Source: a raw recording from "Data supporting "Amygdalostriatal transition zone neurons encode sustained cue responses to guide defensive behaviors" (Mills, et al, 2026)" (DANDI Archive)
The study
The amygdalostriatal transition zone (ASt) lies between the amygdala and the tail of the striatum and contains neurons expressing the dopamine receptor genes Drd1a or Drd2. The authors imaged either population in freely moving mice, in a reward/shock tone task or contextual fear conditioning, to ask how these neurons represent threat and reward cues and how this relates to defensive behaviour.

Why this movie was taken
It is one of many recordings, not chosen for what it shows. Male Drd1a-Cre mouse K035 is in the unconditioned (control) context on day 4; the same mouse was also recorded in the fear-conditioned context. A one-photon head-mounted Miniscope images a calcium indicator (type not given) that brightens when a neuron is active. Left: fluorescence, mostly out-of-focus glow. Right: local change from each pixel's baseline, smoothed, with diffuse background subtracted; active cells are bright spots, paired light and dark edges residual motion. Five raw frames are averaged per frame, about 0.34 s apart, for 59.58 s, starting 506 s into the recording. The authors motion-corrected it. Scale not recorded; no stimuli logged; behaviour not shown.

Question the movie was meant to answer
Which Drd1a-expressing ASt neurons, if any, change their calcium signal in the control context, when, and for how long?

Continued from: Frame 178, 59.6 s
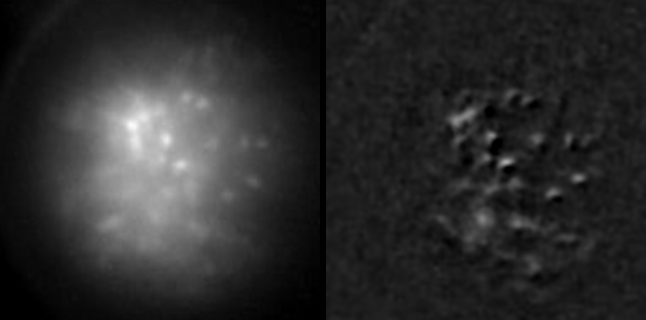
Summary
Drd1a-expressing ASt neurons were sparsely active in this control context: individual cells fired at staggered times while most of the population stayed near baseline, and several of the same cells fired again and again. Elsewhere in striatum, D1 neurons rest hyperpolarised and fire when convergent excitatory input depolarises them. Calcium then enters quickly and is cleared slowly, so each transient probably reports a burst, although spikes were not recorded. Most signals here rose within about 1 s and halved in about 1–3.5 s.

A lower neuron was already active at 0 s and fired again at 40.4 s. The central neuron rose near 10.4, 34.7 and 51.5 s. The upper-left core neuron was active near 1.7, 27.3, 37.7 and 47.5 s, and perhaps near 17 s. One right-edge cell had four brief events, near 18.2, 23.6, 37.2 and 56.2 s; its neighbour had one long event from about 32 s. The upper-right neuron fired near 22 and 44.5 s, and a lower-left neuron near 11.8 and 38.7 s. From about 45 to 54 s activity was strong in three adjacent upper-left neurons. A far upper-left source stayed raised from about 18 to 44 s. A blurred low source, active near 21 s, was raised again at the end. Tissue motion produced most of the paired edges.

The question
Partly answered. Roughly twenty sources changed, with about forty onsets in the minute, mostly for about 2–7 s. The clearest is the central neuron: absent at 9.4 s, strong at 10.4 s, near baseline by 17.5 s, then active again at 34.7–36.0 s and 51.2–56.9 s. The upper-left core neuron (1.3–5, 27–33, 37.7–39 and 47.1–50 s), its neighbours (45–57 s), the low cell (0–4 and 40.4–45 s), the lower-left cell, the upper-right cell and the two right-edge cells are also well supported. Blurred sources at the margins are less certain, though several recur in the same place. Motion may hide weak events, display saturation hides detail in the brightest cells, and crowding and glow prevent an exact count. A one-minute clip from the same mouse in the fear-conditioned context, counted the same way, gave a similar number of onsets (43 against 40). Single minutes without behaviour cannot show what drove the activity or whether context changes it.

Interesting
1. The far upper-left source stayed raised for about 25 s (18–44 s): it climbed for about four seconds and then took about ten to halve, far slower than other events. It could be sustained firing, but its elongated shape also allows a process, overlapping out-of-focus cells or slow baseline drift. Confidence in prolonged firing: low to moderate. Two-photon imaging or recording spikes with calcium would test it.

2. Three adjacent upper-left neurons became active in sequence between about 45 and 50 s. They may share local input, or the order may be chance; across the whole clip, onsets were not clearly more clustered in time than random. Confidence: high that the cells are distinct, low that they are coupled. Extracting cells across the full recording and comparing nearby pairs with time-shuffled traces, after correcting for signal overlap, would test it.

3. A small set of cells fired repeatedly: the core neuron at least four times, one right-edge cell four times and the central neuron three times, at irregular gaps, while many somata showed no clear event. These cells may receive stronger input or be more excitable. Confidence: high for repeated activity, low for cause. Tracking them across both contexts with synchronised behaviour, then slice recordings of re-identified cells, would help.

